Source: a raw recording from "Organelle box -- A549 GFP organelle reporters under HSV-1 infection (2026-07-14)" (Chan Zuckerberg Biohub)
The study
Live A549 human lung adenocarcinoma cells, each well carrying one GFP-tagged organelle marker, are left uninfected or infected with mCherry-tagged herpes simplex virus 1 (HSV-1) at MOI 3 and imaged on a spinning-disk confocal. With this marker there are 17 uninfected fields and 32 infected ones.

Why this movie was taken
It is one uninfected control field, for comparison with the infected wells; it was not chosen for what it shows. Top left: GFP-tagged ATP1B3, a plasma membrane marker, as a maximum projection that may not span the cells' whole depth. Top right: label-free phase, reconstructed from brightfield, one plane. Bottom left: the virus's mCherry channel, one plane; no virus was added to this well. Bottom right: Hoechst (DNA), one plane. Seven frames, at 0, 3, 6, 9, 12, 15 and 18 h after virus was added to the infected wells; 0.351 µm per pixel. Cells can move, divide or detach unseen between frames. Fluorescence is shown with gamma 0.7 and fixed contrast, and the brightest parts can saturate. Bleaching, drift and focus are not corrected. Fields of one well may overlap and are not independent replicates.

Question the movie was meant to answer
Without virus, what do the cells, their ATP1B3-GFP signal and their nuclei look like over 18 h, as a baseline for the infected wells?

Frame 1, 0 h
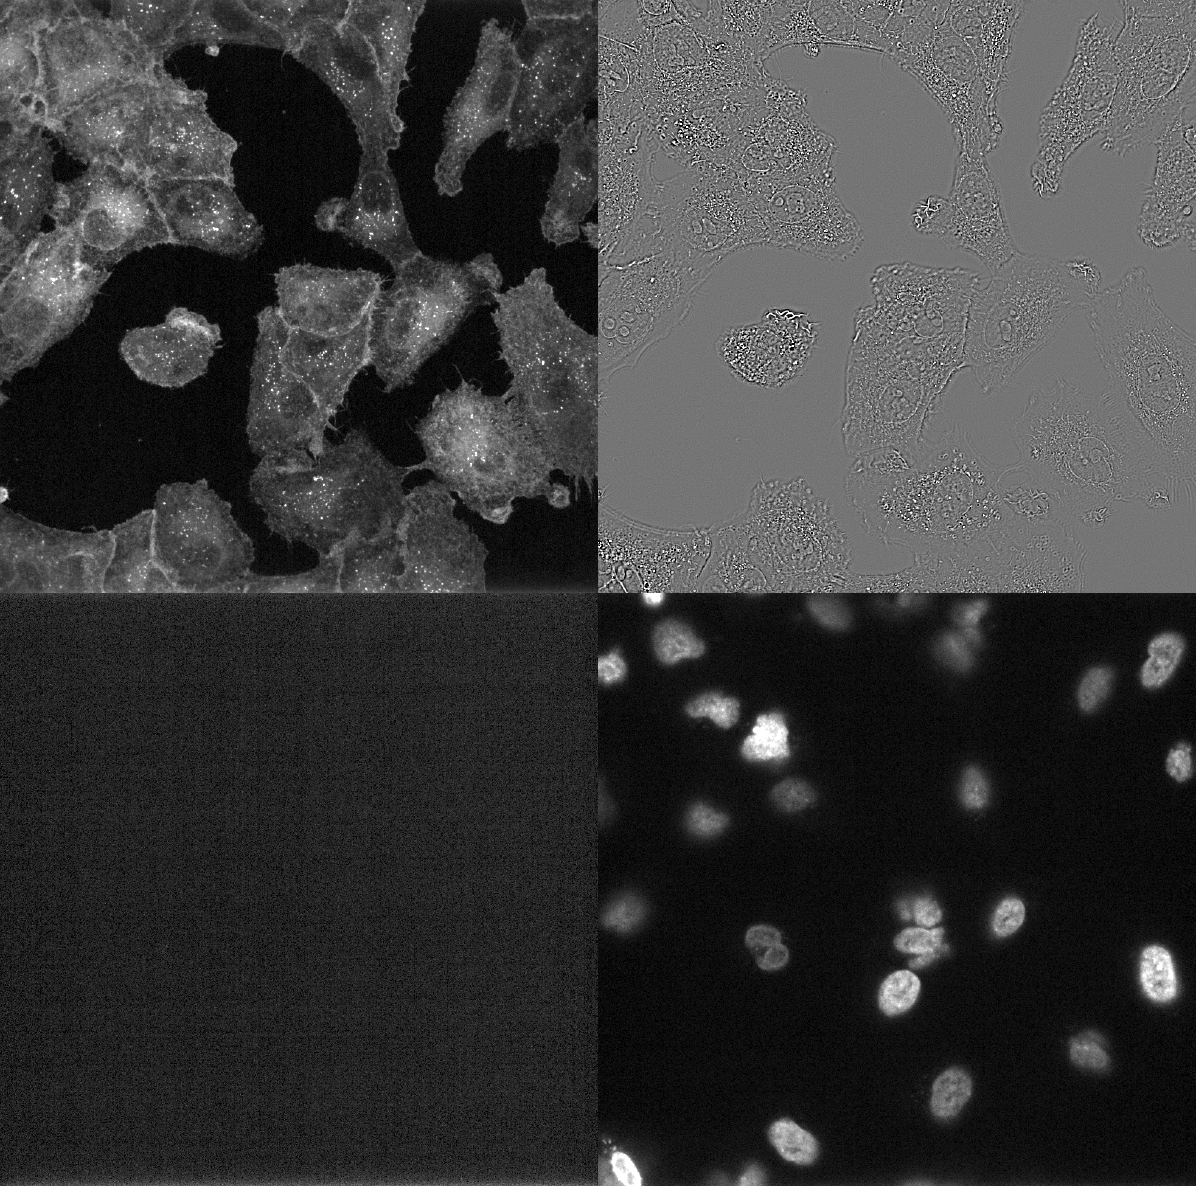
These A549 lung epithelial cells are kept osmotically balanced by the Na,K-ATPase, which exports sodium and imports potassium. Its β subunits, such as ATP1B3, are known to help the catalytic α subunit fold, leave the ER and reach the surface, so ATP1B3-GFP reports both the plasma membrane and the traffic feeding it. HSV-1 is known to remodel membranes, chromatin and adhesion; this well shows what the same cells do without it.

At 0 h the cells form spread islands with open substrate between them. ATP1B3 outlines the cell borders, is strongest where neighbours' membranes meet, and marks fine spikes at free edges, probably filopodia or retraction fibres. Bright intracellular puncta are probably endosomes or lysosomes holding internalised pump, though secretory carriers are possible, and the haze around nuclei could be ER and Golgi pools or surface membrane collapsed into the projection.

Most nuclei are oval with textured chromatin and dark gaps that fit nucleoli, and no clear mitotic figure is visible. Some are lobed or clustered, and one compact, isolated cell holds a bilobed or paired nucleus, so irregular nuclei exist here without virus. One very bright, knobbly nucleus may have condensed chromatin or more DNA; blurred ones probably lie out of plane. The mCherry channel shows only background, as expected.

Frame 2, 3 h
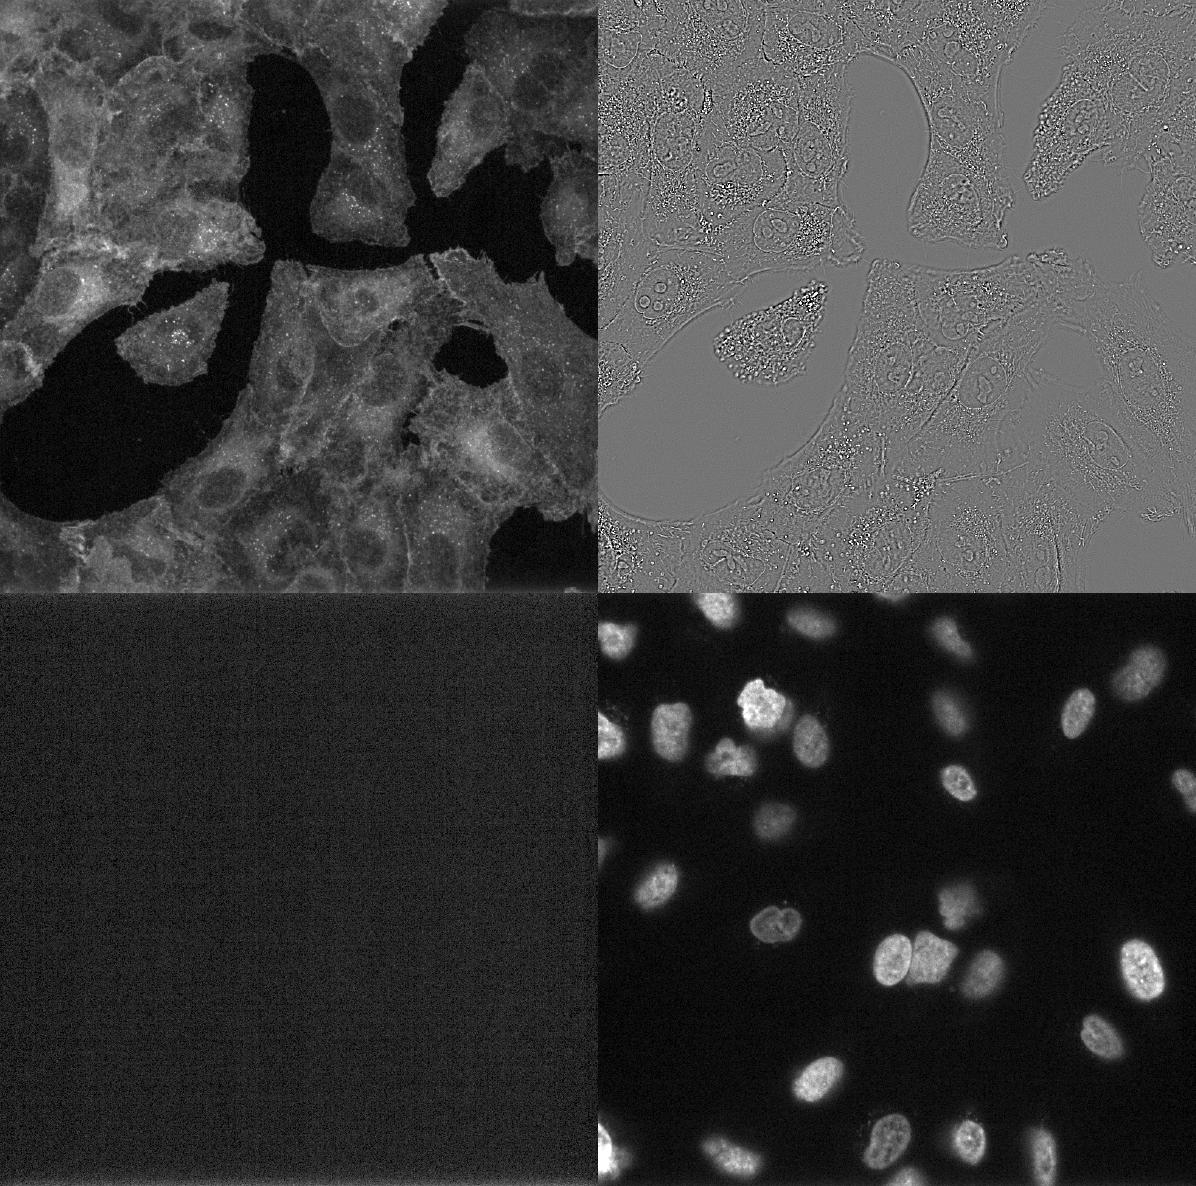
Over these 3 h the cells have spread and migrated into open substrate, and the central island has joined the cells below it into a broader sheet. This probably reflects actin-driven protrusion and new adhesions, perhaps including recovery from handling. Contact was also lost: the strand from above no longer touches the central island, so these junctions are still remodelling. The isolated cell has flattened and tapered, with brighter ATP1B3 puncta now gathered near its nucleus, but it remains isolated.

Elsewhere ATP1B3 puncta look dimmer and the signal more even. Fewer pump-bearing endosomes is possible, but thinner cells, bleaching or a focus shift could also explain it.

The crowded central nuclei are now more separated, probably as their cells spread, though some remain irregular. The very bright, knobbly nucleus persists without dividing, making mitotic condensation unlikely; the isolated cell's nucleus still looks bilobed or paired. mCherry stays at background.

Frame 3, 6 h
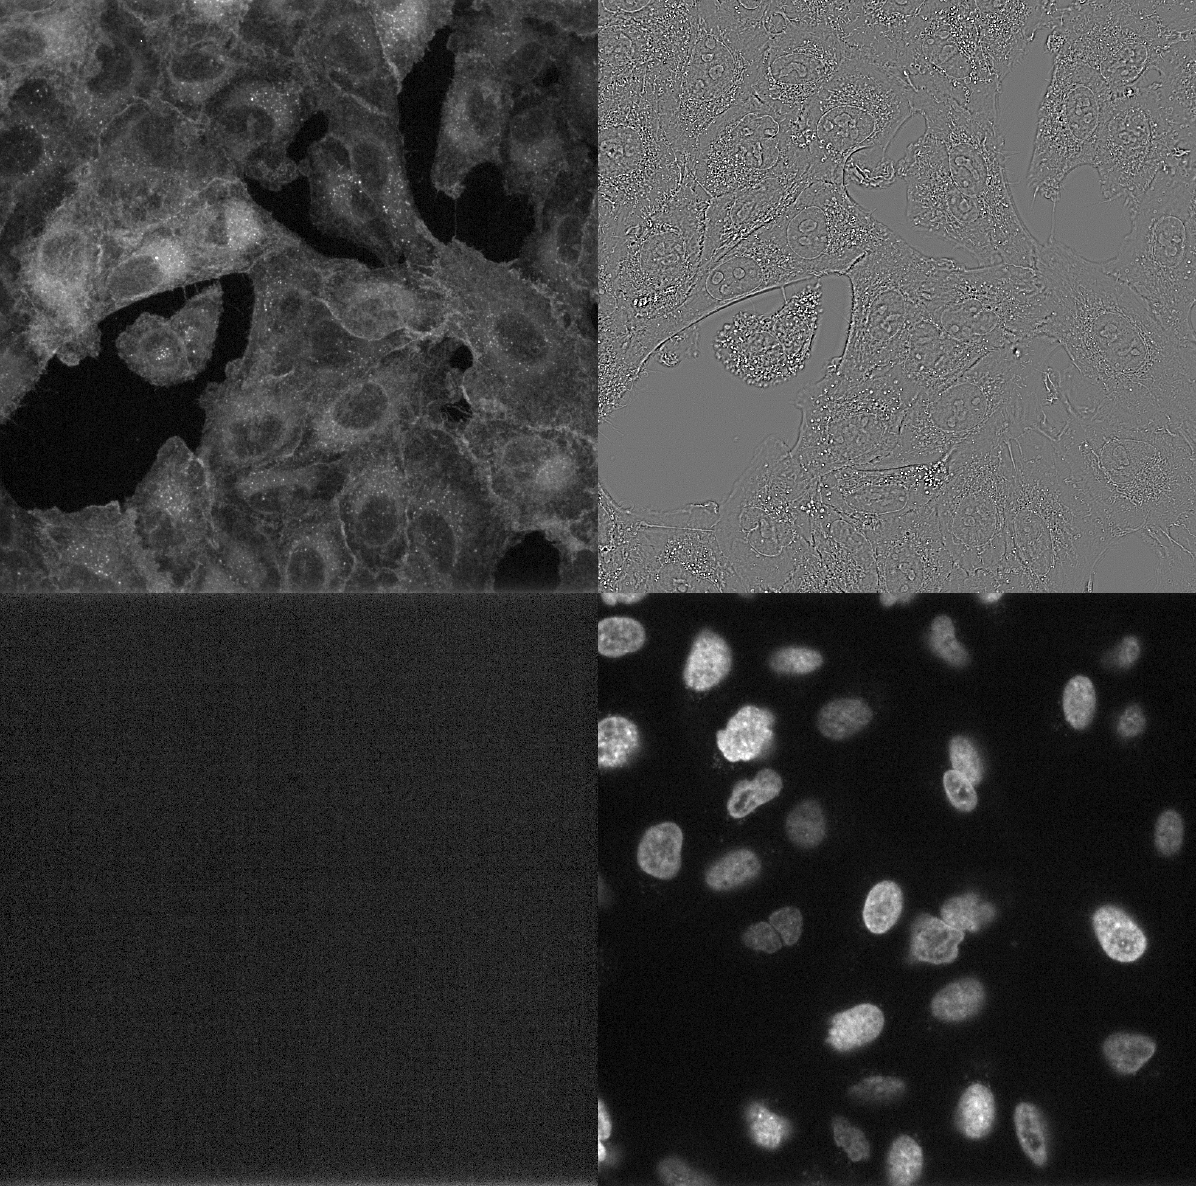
The cells keep closing open substrate, and the separate islands now form a nearly continuous sheet. The upper-left cells have joined the central group, the strand from above has regained contact with it, and the hole among the right-hand cells has shrunk. The contact lost by 3 h was therefore temporary. The smooth, concave edge above the isolated cell suggests a margin under tension, perhaps from a contractile actin cable. Fine fibres reach from that edge toward the isolated cell, probably filopodia or retraction fibres.

ATP1B3 still marks contacts and puncta. Brighter patches beside some upper-left nuclei may be secretory or recycling pools, or simply thicker cytoplasm.

The isolated cell now shows two abutting nuclei, and a curved ATP1B3 line runs between them to a notch in the outline. Membrane between the nuclei favours two closely pressed cells, perhaps sisters, over one binucleate cell, although a surface fold could look similar. In the upper right, one large nucleus has been replaced by two small, matched ones in separate cells, each about 40% of its area: probably the first division here, unless two overlapping nuclei moved apart. A dense body between them in phase could be a midbody remnant. The bright, knobbly nucleus still has not condensed into mitotic chromosomes. Other nuclei new to view may have migrated in or come into focus. mCherry remains at background.

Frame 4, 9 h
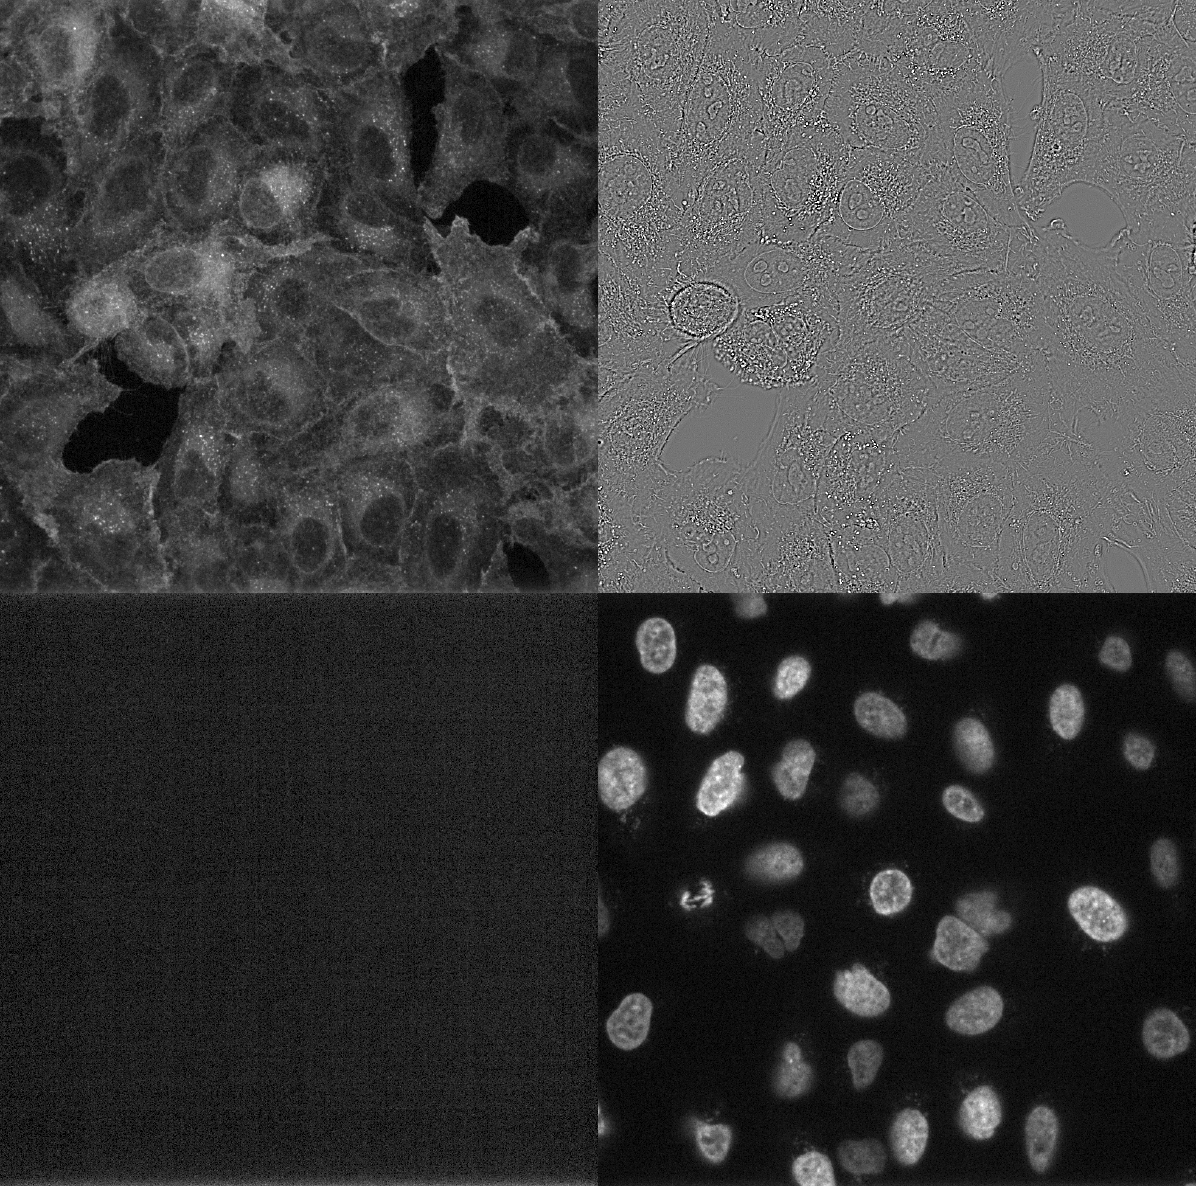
One cell beside the formerly isolated pair has entered mitosis, the first clear mitotic figure here. Its Hoechst signal has condensed into bright, rod-like clumps not yet aligned in a plate, which best fits prometaphase. Phase shows a rounded outline, as expected when cortical tension rises and adhesions are released; the spikes below it are probably retraction fibres. A cell in this place was already about twice as ATP1B3-bright as its surroundings while spread at 6 h, so high expression probably explains most of its brightness and rounding adds only a little. Rounding alone cannot be read as infection damage in the infected wells.

In the central sheet, another nucleus has become round, with chromatin bunched against its rim. This could be early prophase, although phase still shows a nucleolus-like body, so late G2 is possible.

The sheet has filled the upper central gap and now covers about 95% of the field. The tense margin has disappeared as cells reached the isolated pair, which now touches the sheet. One of its two nuclei looks lobed, but the ATP1B3 line still separates them, so two neighbouring cells remain the better reading.

A pair of overlapping nuclei above the centre has separated, suggesting two neighbouring cells. ATP1B3 still marks borders and puncta, with a bright patch beside one nucleus. mCherry stays at background.

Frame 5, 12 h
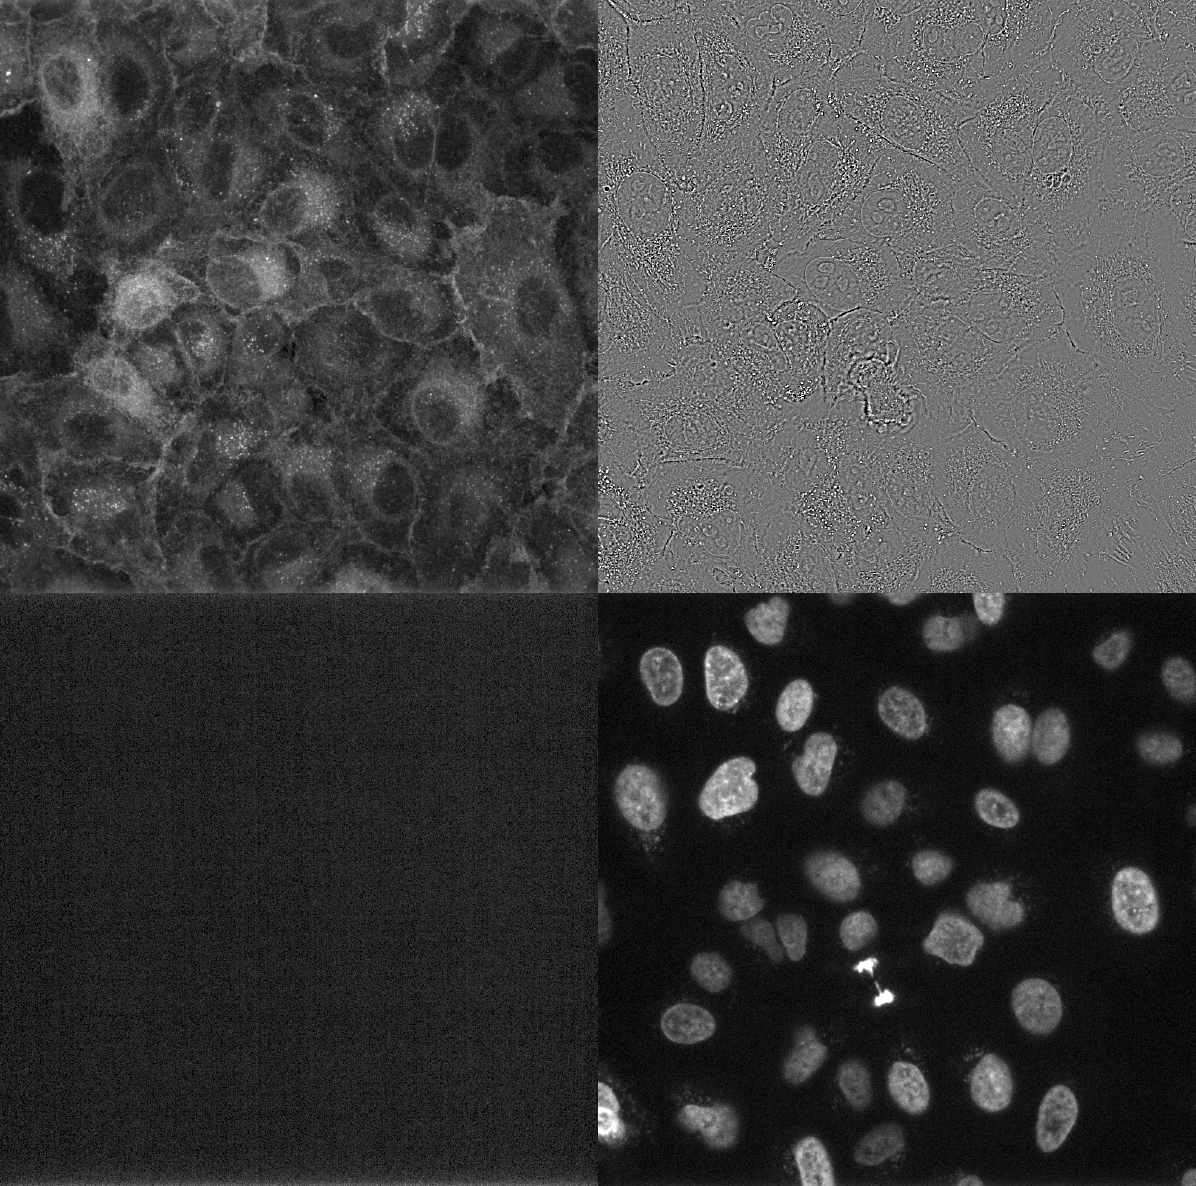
A second cell, in the centre of the sheet, is dividing. Its two compact DNA masses are joined by a thin Hoechst strand: late anaphase or telophase with a chromatin bridge. Unresolved sister chromatids or a fused chromosome could cause this, so segregation errors can occur here without virus. The paired, ruffled outline in phase fits a blebbing cortex. The dividing cell lies near where a bright, textured nucleus sat at 9 h, but the 3 h gap leaves its parentage uncertain.

Two other divisions probably finished between frames. The earlier prometaphase cell has given way to two small nuclei in ATP1B3-bright cells; they stay bright while the new mitotic cell is dim, again pointing to expression differences. The round, rim-condensed nucleus seen at 9 h has been replaced by two small nuclei on opposite sides of its former position. Together they hold most of its Hoechst signal, so they are probably its daughters.

The formerly isolated pair now shows two well-separated nuclei with an ATP1B3 line between them, strengthening the two-cell interpretation.

Migration and spreading have closed the remaining large gaps, making the sheet nearly confluent. Hoechst puncta around several nuclei coincide with ATP1B3 puncta about twice as often as chance predicts, so some are probably dye or fluorescent material in endosomes or lysosomes; mitochondrial DNA could be among the rest. mCherry stays at background.

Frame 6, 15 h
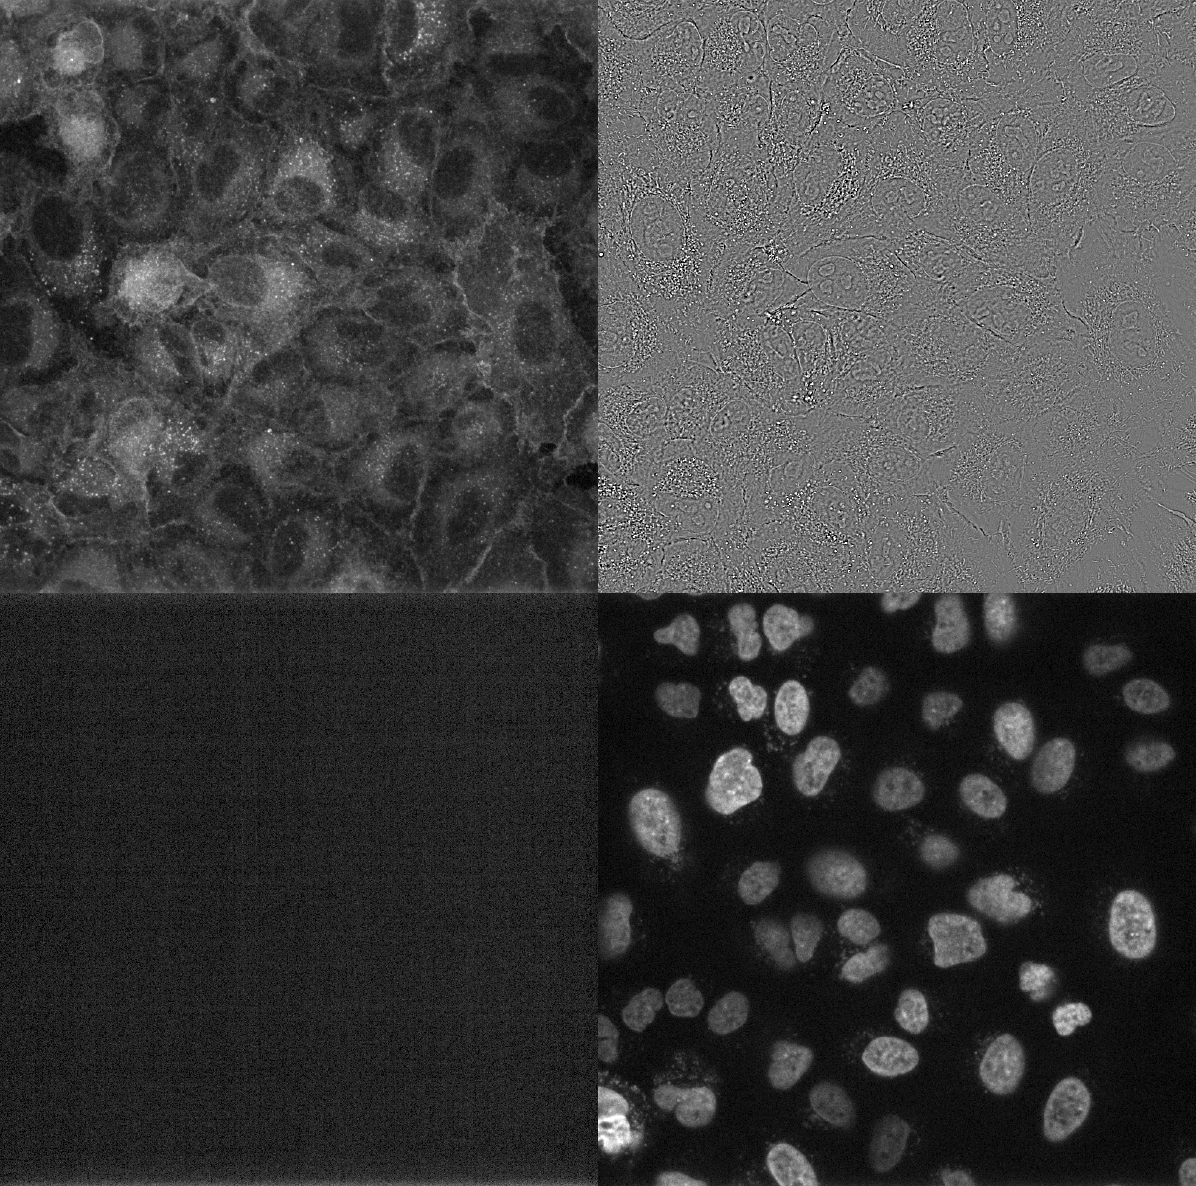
The sheet has gone through a burst of division, mostly between frames. In the upper left, two large nuclei have been replaced by four small ones in two pairs, probably two sets of daughters. One parent was ATP1B3-bright and now appears as two bright, compact cells, while the other pair lies in dim cells. This supports expression level, passed to daughters, as the main source of brightness differences. A large nucleus in the lower right has likewise given way to two small, bright, irregular nuclei, and similar replacements above the centre and at the left probably mark two more divisions. The typical nucleus is correspondingly smaller, about 220 µm² against 255 µm² at 12 h.

The bridged anaphase cell has left two interphase nuclei nearby, with no visible strand or obvious micronucleus. The bridge may have resolved or broken, but a thin remnant could escape this plane. Small, lobed nuclei can therefore be recent daughters still reshaping and decondensing, not virus damage.

Substrate has reopened at the lower right margin, so near-confluence was not stable. mCherry stays at background.

